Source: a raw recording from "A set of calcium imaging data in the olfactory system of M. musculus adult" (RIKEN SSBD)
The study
In vivo two-photon GCaMP imaging of the adult mouse olfactory system (sensory neuron cell bodies, their axon terminals in glomeruli, and mitral/tufted cells). The collection was made to compare activity during nasal airflow (natural breathing, artificial sniffing or continuous flow) and during odors at several dilutions.

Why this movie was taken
One full-field odor trial among many, in a living tracheotomized mouse. GCaMP3 (brighter when calcium rises) is in mitral/tufted cells, inferred to be their dendrites in glomeruli. Odor: jasmone 1:100 (dilution inferred from the file name); artificial sniffing, one cycle per 0.6 s (inferred). Both panels show the same 509 x 509 µm field, 1.99 µm per pixel. Left: fluorescence in gray, lightly smoothed. Right: dF/F against the 48-53 s mean, blurred 4 µm; black no change, red +30%, yellow +80%, white +150% or more, blue -25%, cyan -50%. 88 frames, 0.429 s apart, 3-frame running mean, covering 39.9-77.3 s of 81 s. Odor onset is not recorded; about 55 s is inferred from other trials' signals, and offset is unknown. No motion or bleaching correction; detector offset not subtracted. Single sniffs are not resolved; flicker or banding may be aliasing.

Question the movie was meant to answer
Does the calcium signal change around the inferred odor time, and if so where, when and in which direction?

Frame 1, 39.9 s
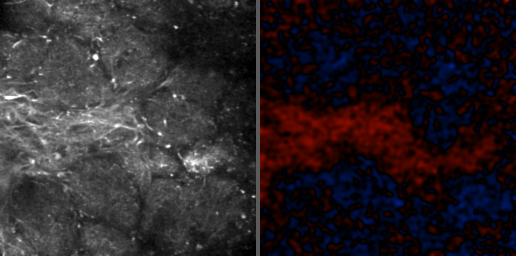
Mitral and tufted cells, the output neurons of the olfactory bulb, fill this field with GCaMP3-labelled processes. Rounded, dim territories about 100 µm across are probably glomeruli, where sensory axons carrying one receptor type excite the cells' dendritic tufts. Between them runs a brighter mesh of fibres, probably dendrites and other mitral/tufted processes, with scattered bright spots that may be small cell bodies or cut processes.

Airflow alone can excite sensory neurons, some of which are known to be mechanosensitive, and local inhibitory interneurons then shape the output. Artificial sniffing therefore gives these cells a rhythmic drive before any odor arrives. The trial asks whether jasmone adds to that drive, suppresses it, or recruits only certain glomeruli.

The odor has presumably not come yet, but the network is not uniform. Calcium in the fibre mesh and the bright tuft at its end sits modestly above its 48-53 s level, while several neighbouring glomeruli sit slightly below theirs. The edge of the raised zone curves around a glomerulus, so it follows anatomy, unlike a straight scan band. Ongoing or sniff-driven activity could explain it; so could slow drift in focus or aliasing of the sniff cycle. One frame cannot separate these.

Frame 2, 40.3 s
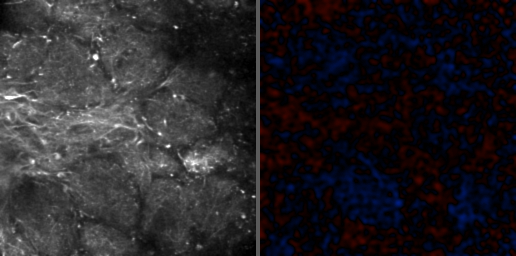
The calcium rise in the fibre mesh was brief. Within one 0.43 s step, the mesh and the tuft at its end fall from about 7-10% above their 48-53 s level to within a few percent of it, while the fibres stay in place. The first frame averages fewer than the usual three, so it smooths fast swings much less. An ordinary sniff-locked swing in mitral/tufted processes, caught near its peak, would therefore look unusually large there, and no exceptional burst is needed. A momentary focus change remains possible. The speed argues against the slow drift I considered earlier as the cause of the raised zone.

The neighbouring glomeruli did not follow. The one bordering the mesh and another farther along remain a few percent below their later level, so their low signal is not simply a counterpart of the mesh's rise. They may have had weaker ongoing drive at this time, though slow drift could still explain them. The odor has presumably not arrived.

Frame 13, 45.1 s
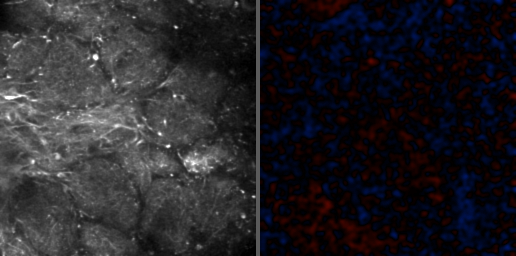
Mitral/tufted processes keep fluctuating weakly around their 48-53 s level, with no sustained response, as expected before the presumed odor. Calcium in the fibre mesh rises by only a few percent at 41.6, 42.9 and 44.6 s, each time returning to its reference within about a second. Around 43.3-43.8 s, as the mesh falls, the rise appears instead in a glomerulus beyond its branching end and along the rim of another near the bright tuft. Now the mesh is neutral and two glomeruli on the same side of it as that rim are faintly raised.

The glomerulus bordering the mesh was low at first but returned near its later level within about two seconds, making slow drift an unlikely explanation there. Different regions rise and fall at different times, which probably reflects rhythmic sniff-driven input arriving or being sampled at different phases, possibly shaped by local inhibition. Small focus shifts could produce similar patches, since the fibres stay in place but changes are only slightly above the noise. These fluctuations set the background that any jasmone response must exceed and outlast.

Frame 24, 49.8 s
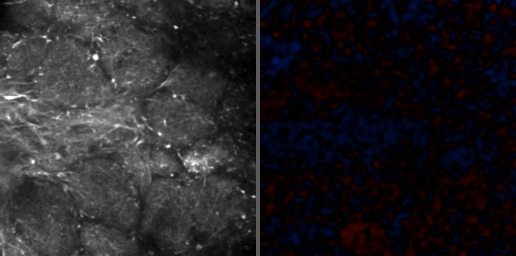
The mitral/tufted processes in the fibre mesh repeatedly rise and relax, as expected if airflow drives them rhythmically without odor. Mesh calcium is modestly up at 45.9 s, near its reference at 46.8 s, up again at 47.6 s together with the bright tuft at its end, faintly up at 48.9 s, and now slightly below. A small glomerulus beyond the mesh is instead raised at 46.8 s and now, when the mesh is not, while the glomerulus bordering the mesh stays low or neutral during the mesh's rises.

The mesh's rises come about 1.3-1.7 s apart, close to the 1.5 s beat expected from sampling 0.6 s sniffs every 0.43 s. The uneven input I proposed earlier may therefore largely be aliased sniff responses. Because the scan reaches different rows at different sniff phases, the alternation need not mean inhibition between regions. No sustained response has appeared, and the swings stay within about 7%; the averaging keeps only about a fifth of a 1.5 s swing, so the underlying sniff responses are probably several times larger.

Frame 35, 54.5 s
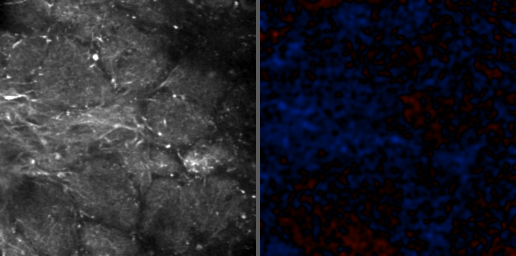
Mitral/tufted activity keeps cycling weakly, but its level may be starting to sag. Calcium in the fibre mesh rises modestly at 50.6 s, together with the bright tuft, and again at 51.9 s, with a slight dip between. That spacing still fits aliased sniff responses. At 52.8 s the mesh then falls to about 5% below its reference, lower than its earlier troughs. At 53.7 s, about when the next rise would be due, it only returns to its reference, and it is now about 4% below it again.

The large glomeruli on one side of the mesh are also slightly low at 52.8, 53.7 and 54.5 s, a little longer than one 1.5 s beat. Weaker sniff-driven input or stronger local inhibition could explain this, but so could slow focus drift or bleaching. The decline is not global: the small glomerulus beyond the mesh, low at 51.5-51.9 s, is raised at 53.7 s and faintly now.

The dip is only a few percent and begins before the inferred onset, so it cannot yet be called a jasmone response. Whether it persists and deepens will decide.

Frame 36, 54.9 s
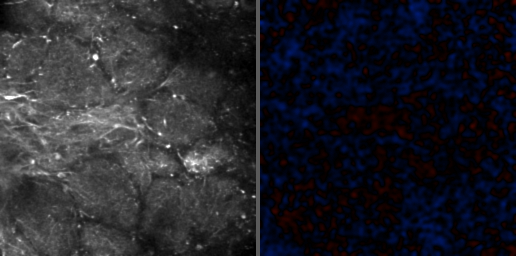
Mitral/tufted processes in part of the fibre mesh have rebounded, so the mesh is still cycling rather than settling into a lower state. Within one 0.43 s step, its middle and the branching end toward the small glomerulus rise from slightly below to faintly above their 48-53 s level, while the opposite end stays near or just below it. The bright tuft only returns to about its reference, so it does not share the rise as it did at 50.6 s.

This weakens the sagging I suggested at 54.5 s, at least for the mesh. The rise comes about 1.2 s after its return to reference at 53.7 s, roughly the interval expected of aliased sniff responses. The large glomeruli alongside remain slightly low, probably from weaker input, inhibition or slow drift.

The inferred odor onset is now close, but a jasmone response would have to outgrow or outlast this swing, which is no stronger than earlier ones.

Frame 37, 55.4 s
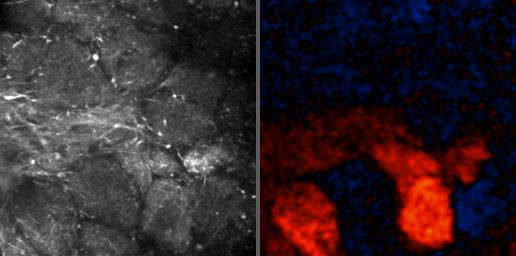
Jasmone has probably reached the nose, because mitral/tufted dendrites in selected glomeruli now show a calcium rise well above the earlier swings. Within one 0.43 s step, the large glomerulus joined to the mesh climbs to about 35% above reference and a second large one to about 20%, while the small territory joining the first to the mesh reaches about 18% and the bright tuft about 12%. The three-frame average probably understates the true jump and, because it also takes in the following frame, may show it slightly early.

Sensory axons carrying jasmone-sensitive receptors are probably exciting these tufts. The glomerulus between the two responders stays near or slightly below reference, and another neighbour is slightly low, as it was before. Such sharp glomerular borders, with fibres in place, argue against focus movement; the low neighbours do not yet demonstrate inhibition.

The mesh rises more broadly but weakly, by about 5%, perhaps as activity spreads into dendrites from active tufts, plus a sniff swing. Glomeruli on the far side remain quiet, but if their rows were scanned before the odor arrived, they could still respond.

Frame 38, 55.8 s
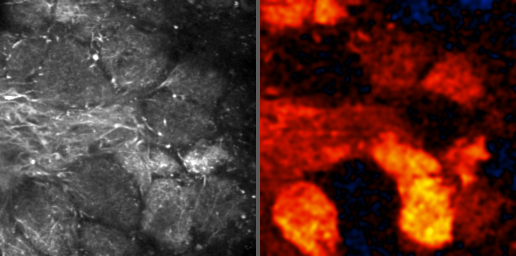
Jasmone now drives a wider but still selective set of glomeruli, and the response has already outgrown and outlasted the earlier swings. In the first responders, mitral/tufted calcium climbs to roughly 60% and 40% above reference, with the joining territory near 45% and the bright tuft near 30%. Part of this climb is the running average taking in a second odor frame, so the underlying rise may have been nearly a step.

Glomeruli on the far side, quiet one step ago, have joined. Two at the field's edge reach about 40%, another about 20%, and a neighbour rises weakly. Their delay of one frame may mean their rows were scanned just before the odor arrived, rather than slower cells.

The glomerulus between the first responders stays near reference, probably because its receptor binds jasmone poorly or inhibition offsets its input. The neighbour that was low now rises to about 14%, which weakens the case for inhibition there. Mesh fibres strengthen to about 20%, probably as excitation spreads through mitral/tufted dendrites.

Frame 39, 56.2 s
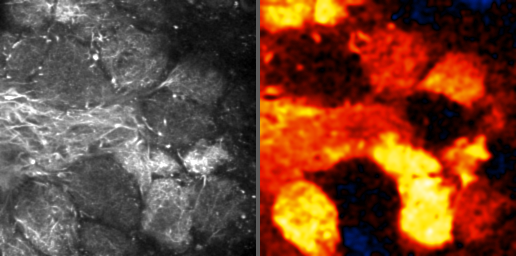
Jasmone keeps recruiting mitral/tufted output, and the same glomeruli respond more strongly. Calcium in the two first responders reaches roughly 80-100% above reference and in the far-side pair at the field's edge about 75-80%, while the weaker far-side responders reach about 30-45%. For the first responders, similar increments over three frames are what the running average would make of an abrupt, sustained rise, so the next frame should show whether they have plateaued.

The mesh now rises about 40-50%, and most, up to roughly 80%, among fibres at the end away from the bright tuft. That end is distant from the strongest responder, so its dendrites may belong to active glomeruli outside this field or depth.

The glomerulus between the first responders still stays near reference, showing the selectivity persists. The large glomerulus across the mesh rises only faintly, possibly from weak input or out-of-focus light, although a small spot inside it, perhaps a crossing process, brightens more clearly.

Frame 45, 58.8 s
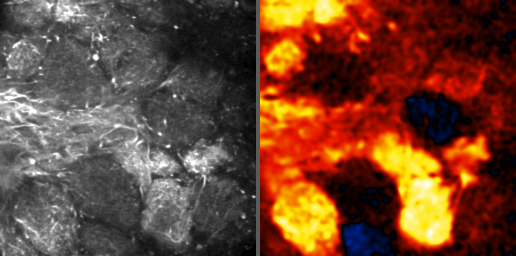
Jasmone's response now splits by glomerulus: strong ones hold, weaker ones fade, one starts late and two fall below reference. The first responders and the far-side edge pair peak near 57 s at about 95-120% and are still at 75-105%, supporting an abrupt, sustained drive blurred by averaging and already declining a little. The weaker far-side responders peak near 56.7 s, then fall to about 15-20%, probably through receptor adaptation or growing inhibition. Odor removal is unlikely while others hold. The mesh declines partly too.

A small glomerulus beside the large quiet one begins to stand out from its surroundings near 57.1 s and climbs to about 65% over the next two seconds, too slowly for scan timing or the average. It reaches half its peak about 1.3 s after the strongest responder does. Slow odor build-up at its receptors or release from inhibition could explain it. The spot I placed inside the large glomerulus at 56.2 s lies at this glomerulus's border.

Calcium stays below reference in a glomerulus bordering the mesh's end, by only about 2-3%, and in another beside a first responder, by about 7%, outlasting the 1.5 s beat. Lateral inhibition is possible, but lost sniff-driven input is at least as likely: in other mouse glomeruli, suppressed mitral/tufted calcium nearly always came with reduced glutamate input (PMC8059884).

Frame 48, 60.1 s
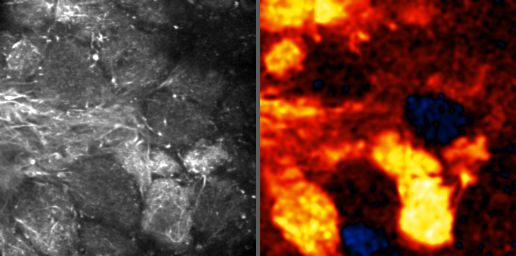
Jasmone's strong drive persists while the weaker mitral/tufted responses keep shrinking, so the contrast between glomeruli sharpens. Calcium in the first responder joined to the mesh and in the late small glomerulus stays near its earlier level, about 90-100% and 60-65%. The other first responder softens to about 65% and the far-side edge pair to about 70-90%. The steady strongest response suggests odor is still present and argues against bleaching as the cause of the fading elsewhere.

The weaker far-side glomeruli drop further, to only about 10-15%, one of them mostly after 59.2 s, and the mesh's middle fades with them. Receptor adaptation or inhibition could explain this, though part of the step may be a sniff-aliasing swing.

The suppressed glomerulus at the mesh's end now lies below reference across more of its territory, still within its borders, though by only about 3%. Inhibition from local interneurons or lost sniff-driven input could cause this, and less stray light from the fading surroundings could contribute. The other suppressed glomerulus stays about 8% below reference, so its suppression is sustained.

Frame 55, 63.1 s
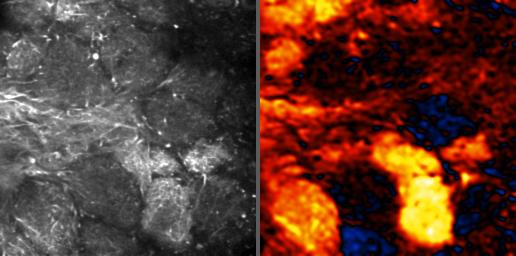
Jasmone's drive still holds in the strongest mitral/tufted tufts, but decline now reaches other strong responders. The first responder joined to the mesh stays at 85-95% above reference, riding on a small swing at the 1.5 s beat, so sniffs probably still modulate its drive. The other first responder and the late small glomerulus slide gradually to about 45-55%, the far-side edge pair softens to about 55-70% and the mesh fades further. Such unequal decay probably reflects receptor adaptation or growing inhibition rather than odor removal.

One of the weaker far-side responders, just beyond the suppressed glomerulus, partly recovers from about 60.9 s to roughly 20%, holds until 62.7 s, then drops to about 11%. That slightly exceeds one 1.5 s beat, so a brief release from inhibition is possible, but aliasing remains plausible.

The suppressed glomerulus at the mesh's end is most uniformly low around 61.0-61.4 s, about 5% below reference, and patchier now. Between 62 and 63.1 s the tissue slips sideways by about 1.6 µm, and fine streaks of apparent loss line the fibres across the field. The latest weakening of suppression, and the new dip beside the strongest responder, are therefore uncertain.

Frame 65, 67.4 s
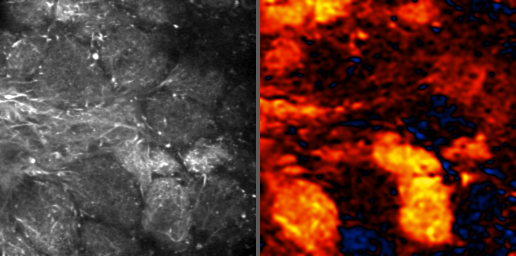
Jasmone's drive finally starts to weaken in the strongest mitral/tufted tuft, while inhibition, if that is the cause, eases in one neighbour. The first responder joined to the mesh holds near 80-90% until about 66.6 s, then slips to roughly 60% by 67.4 s, with the joining territory dimming slightly. The other first responder holds near 50% and the far-side edge pair slips only slightly, so odor removal is not yet evident; local adaptation, inhibition or a small focus shift could explain the drop. Another glomerulus along the far-side edge has instead kept climbing slowly, to about 30-35% from 64.4 s, showing that fading is not uniform and that some drive is still building.

The suppressed glomerulus at the mesh's end is low again at 64.0-64.4 s, then returns close to reference from 65.3 s and looks patchy. Its inhibition may be relaxing as surrounding activity declines. The other suppressed glomerulus remains about 6-8% low.

The weaker responder just beyond rises again to about 20% at 64.0-65.3 s, dips at 66.1 s and returns. This repetition makes the one-off release I suggested at 63.1 s less likely than recurring input or sniff aliasing. The tissue keeps its new position, displaced by 1.6 µm, so fine streaks along the fibres persist.

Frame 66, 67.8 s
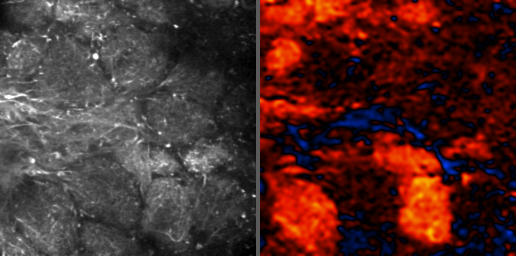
Jasmone's drive now seems to be failing across the network, making odor removal or dilution the likeliest explanation. Within one 0.43 s step, mitral/tufted calcium falls in both first responders, to roughly 45% and 33%, in the joining territory from about 60% to 30%, and in the far-side edge pair to about 35-40%; the bright tuft weakens too. The running average probably blurs a sharper fall. The slip I called possibly local at 67.4 s may have been its beginning.

The suppressed glomerulus at the mesh's end rises slightly above reference while its excited neighbours decline, and the other suppressed one becomes shallower. Such opposite changes fit inhibition relaxing as its drive is withdrawn, or sniff-driven input returning, and argue against uniform dimming. The late small glomerulus even brightens, from about 31% to 38%, so decay is not universal; an odor-offset response or release from inhibition could do this, as could a sniff-aliasing swing.

Fibres along the mesh's middle now dip below reference, perhaps from lingering inhibition or lost excitation. A sniff-aliasing swing or slight focus shift could also do this, so the dip must persist to count.

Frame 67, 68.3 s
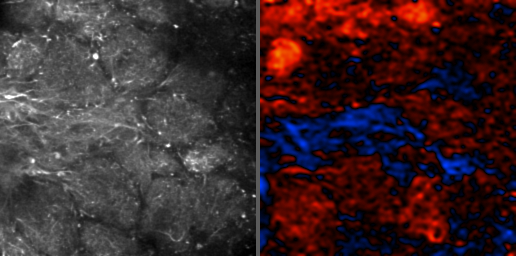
Jasmone's drive has collapsed in the first responders, making odor withdrawal the best explanation. Within one step, mitral/tufted calcium in both falls to about 12% above reference, while the joining territory drops from about 30% to around its reference, patchily below it. The running average probably blurs an even sharper loss of input. The glomerulus between them stays about 6% positive, so this is not uniform dimming, and the fibres do not move further.

The strong far-side edge pair keeps about 25%, another glomerulus along that edge about 30%, and the late small one holds its slight gain near 38%. Far-side glomeruli also lagged at onset, so their rows may again have been scanned before the change; slower odor clearance at their receptors is another possibility, as is an offset response in the late one, since neurons around glomeruli can respond to odor offset (PMC3578271).

The mesh dip now spreads along the fibres, to about 7%, and into the bright tuft, strengthening the case for a real after-response, perhaps lingering inhibition outlasting excitation. It has not yet outlasted a 1.5 s beat. The previously suppressed glomerulus at the mesh's end rises to about 7% above reference, consistent with its inhibition having eased or its sniff-driven input having returned.

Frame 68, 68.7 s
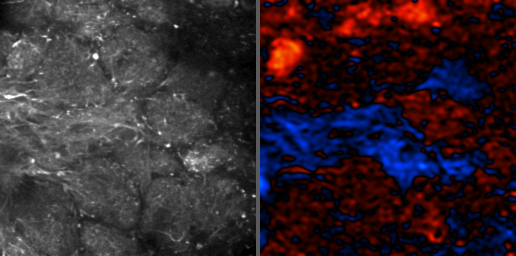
Jasmone-driven excitation now gives way to an undershoot in some mitral/tufted processes. The territory joining the strongest responder to the mesh, excited only a second ago, goes from patchily to almost uniformly below its pre-odor level, by roughly 15%. The first responders themselves fall only to about 5% above reference. Lingering inhibition, after-hyperpolarization or weaker sniff-driven input through adapted receptors could each leave such a dip.

The mesh stays about 7% low along its fibres, and the glomerulus just beyond the formerly suppressed one dips more evenly. That suppressed neighbour stays about 8% above reference, so this is not general dimming. The mesh dip has lasted about 0.9 s, still short of the 1.5 s beat.

On the far side, the strong edge pair drops to about 12% and near zero, while the slow-building glomerulus along the same edge keeps roughly 30% and the late small one about 38%. The edge glomeruli share scan rows, so scan timing, which I offered at 68.3 s, cannot explain their divergence; slower odor clearance or glomerulus-specific decay is likelier.

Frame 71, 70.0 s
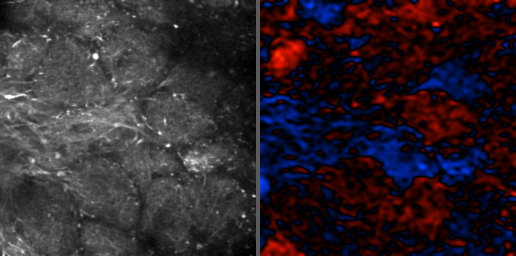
The undershoot left by jasmone has now outlasted the 1.5 s beat, so a sniff-aliasing swing no longer explains it well. Mitral/tufted calcium in the mesh has been low for about 2.2 s. The joining territory is deepest near 69.1 s, about 15% below reference, then becomes shallower along with the mesh, whose middle fibres break up toward reference by 70.0 s. A transient after-inhibition or after-hyperpolarization wearing off would fit; adapted receptors regaining their sniff-driven input could look similar.

The formerly suppressed glomerulus at the mesh's end moves the other way, staying evenly raised at about 10% above reference. This may be rebound after inhibition, or stronger sniff-driven input, while the glomerulus just beyond it stays low.

The late small glomerulus finally decays, from about 38% at 68.7 s to about 22%, and the slow-building edge glomerulus falls to about 15%, suggesting slow odor clearance or slow calcium decay. One member of the strong edge pair dips progressively to about 11% below reference, whereas a corner territory at the opposite edge rises to about 18%, so recovery, like the response, differs by glomerulus.

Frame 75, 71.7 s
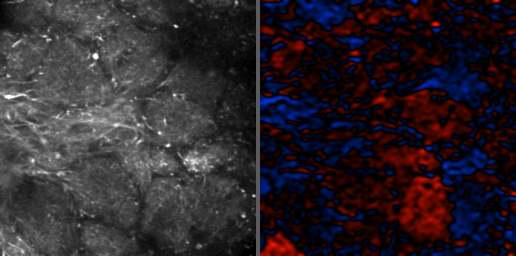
The mitral/tufted network is coming out of its post-jasmone undershoot, unevenly. The joining territory grows steadily shallower from 70.4 s, passes its pre-odor level near 71.3 s and reaches about 10% above it. The large glomerulus bordering it, the strongest responder itself, which never fell below reference, brightens sooner, from about 5% to 10-13%, within sharp borders, while its neighbour and the bright tuft stay low. Fading inhibition or returning sniff-driven input could produce this local rebound.

Mesh recovery is not smooth: the fibres sink again at 70.9-71.3 s before most return near reference, so the recovery I described at 70.0 s was partly a swing, probably an aliased sniff response superimposed on the undershoot. The formerly suppressed glomerulus peaks near 11% just when the mesh is low, then eases. The two overlap in scan rows, so scan timing alone cannot explain their opposition; inhibition or different sniff phases might.

The late small glomerulus keeps declining, to about 6%, as expected of lingering odor drive dying out.

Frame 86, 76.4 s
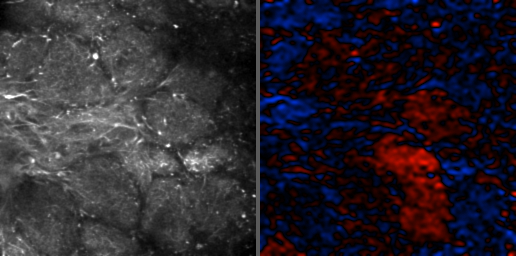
The mitral/tufted network is not simply returning to baseline: it carries a second, slower rise that moves between neighbouring territories. Calcium in the large glomerulus that had responded most strongly peaks at about 17% near 73.4 s, then slides toward 10%. The adjoining territory that links it to the mesh keeps climbing, reaching roughly 20% at 74.7 s, and stays near 16% after a dip at 75.6 s. Rebound from inhibition or recovering sniff-driven input could overshoot like this. The bright tuft and the neighbouring glomerulus stay low, which excludes a uniform change but not a small focus shift that favours some structures.

The mesh still swings, low at 72.6 and 75.6 s, when the formerly suppressed glomerulus is again up. These swings fit the 1.5 s beat, so they probably reflect sniff responses of differing phase, and only that glomerulus's persistent positive offset, about 8%, suggests rebound.

The late small glomerulus finishes its decay and slips about 7% below reference by 76.4 s, a delayed undershoot consistent with its delayed response.

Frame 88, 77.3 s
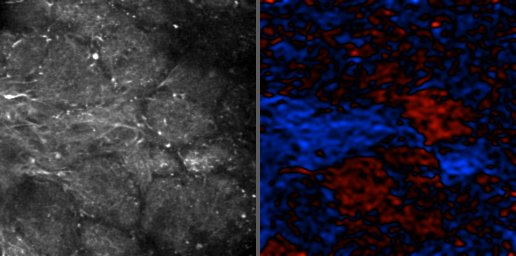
The mitral/tufted network ends the recording still swinging in opposite directions between territories, so the fate of its second rise stays open. Calcium in the joining territory slips to about 11% at 76.9 s, then drops to about 3% at 77.3 s, while the strongest responder beside it fades to about 2%. In the same last step, the mesh sinks broadly to about 10% below reference and the bright tuft to about 12%. The final frame, like the first, averages fewer than three frames, so it smooths sniff swings less and exaggerates this step relative to earlier ones.

The formerly suppressed glomerulus instead stays up at about 10%, and another glomerulus bordering the mesh rises to about 6%, so this is not uniform dimming. The mesh was last low at 75.6 s, close to the 1.5 s beat, so aliased sniff responses of differing phase are the likeliest cause, with local inhibition or a slight focus change possible. The end of the rise is therefore uncertain.

Overall, jasmone probably drove a selective, sustained excitation and some weak suppression, followed by glomerulus-specific after-responses that have not settled within this record.

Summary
Mitral/tufted cells collect excitation from receptor-specific sensory axons in glomeruli, while local interneurons are known to shape that output. From 39.9 to 54.9 s, their calcium swung by a few percent, most clearly in the fibre mesh. The 1.5 s spacing matches aliased 0.6 s sniff responses, which the averaging shrinks to about a fifth.

From 55.4 s, presumably as jasmone arrived, selected glomeruli rose almost in a step, the strongest reaching 95-120% above reference by about 57 s. One small glomerulus stood out only from near 57.1 s, and one at the far edge built up slowly to 30-35%. A large glomerulus between responders stayed near reference, and two others fell about 3-8% below it. Weaker responses faded first while the strongest held at 80-90% until about 66.6 s, probably through unequal adaptation or inhibition.

Between 67.4 and 68.7 s most excitation collapsed, probably because odor was withdrawn. The late glomerulus briefly brightened, then decayed over several seconds. The mesh and bright tuft dropped below reference and the territory joining the strongest responder to the mesh dipped about 15%. From about 70.4 s, the strongest responder itself and then the joining territory rose again, to about 17-20%. Opposing swings continued to 77.3 s.

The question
The movie answers this clearly for a calcium change near the inferred odor time, but only partly for its cause. The 54.9 s frame shows weak fluctuation; 55.4-56.2 s shows excitation growing within sharp glomerular borders. At 60.1 s, strong increases coexist with near-reference and weakly suppressed glomeruli, so direction depends on place. Excitation lasted about 12 s and collapsed by 68.3-68.7 s, leaving local undershoots and later rises. Opposite neighbouring changes argue against global focus change or bleaching. The tissue slipped about 1.6 µm near 62-63 s, which explains fine streaks along fibres but not the after-responses, because two neighbouring jasmone trials of the same field, with smaller or later shifts, show the same map, onset, offset and undershoots. The response is therefore locked to the trial. Without recorded odor times or a blank trial, attribution to jasmone remains an inference, and sniff aliasing clouds the weak signals.

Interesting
The glomerulus at the mesh's end sat about 3-5% low during odor, then about 8-10% above reference afterwards, in all three trials. This could be lateral inhibition followed by rebound, or sniff-driven input lost and regained; in other mouse glomeruli, suppressed mitral/tufted calcium nearly always came with reduced glutamate input (PMC8059884). Confidence is high for the sign reversal, low for the mechanism. Sensory-axon or glutamate imaging and local GABA-receptor block would separate them.

One small glomerulus reached half its peak about 1.1-1.3 s after the strongest responder across the three trials, brightened slightly as odor drive collapsed, outlasted most others and later undershot. Slow odor build-up and clearance, a receptor with slow kinetics, or an offset response could explain this. Confidence is high for the delay, moderate for the offset brightening, low for the cause. Measuring odor concentration, varying dilution and imaging its sensory axons would test it.

The mesh and joining territory fell below reference after odor, while the strongest responder did not and then rose a second time. The mesh also kept swinging against the formerly suppressed glomerulus, which shares its scan rows. This may combine after-inhibition with different sniff phases. Confidence is high for the undershoot, moderate for the opposition, low for the mechanism. Faster imaging locked to sniffs, continuous flow and an activity-independent dye to track focus would test it.

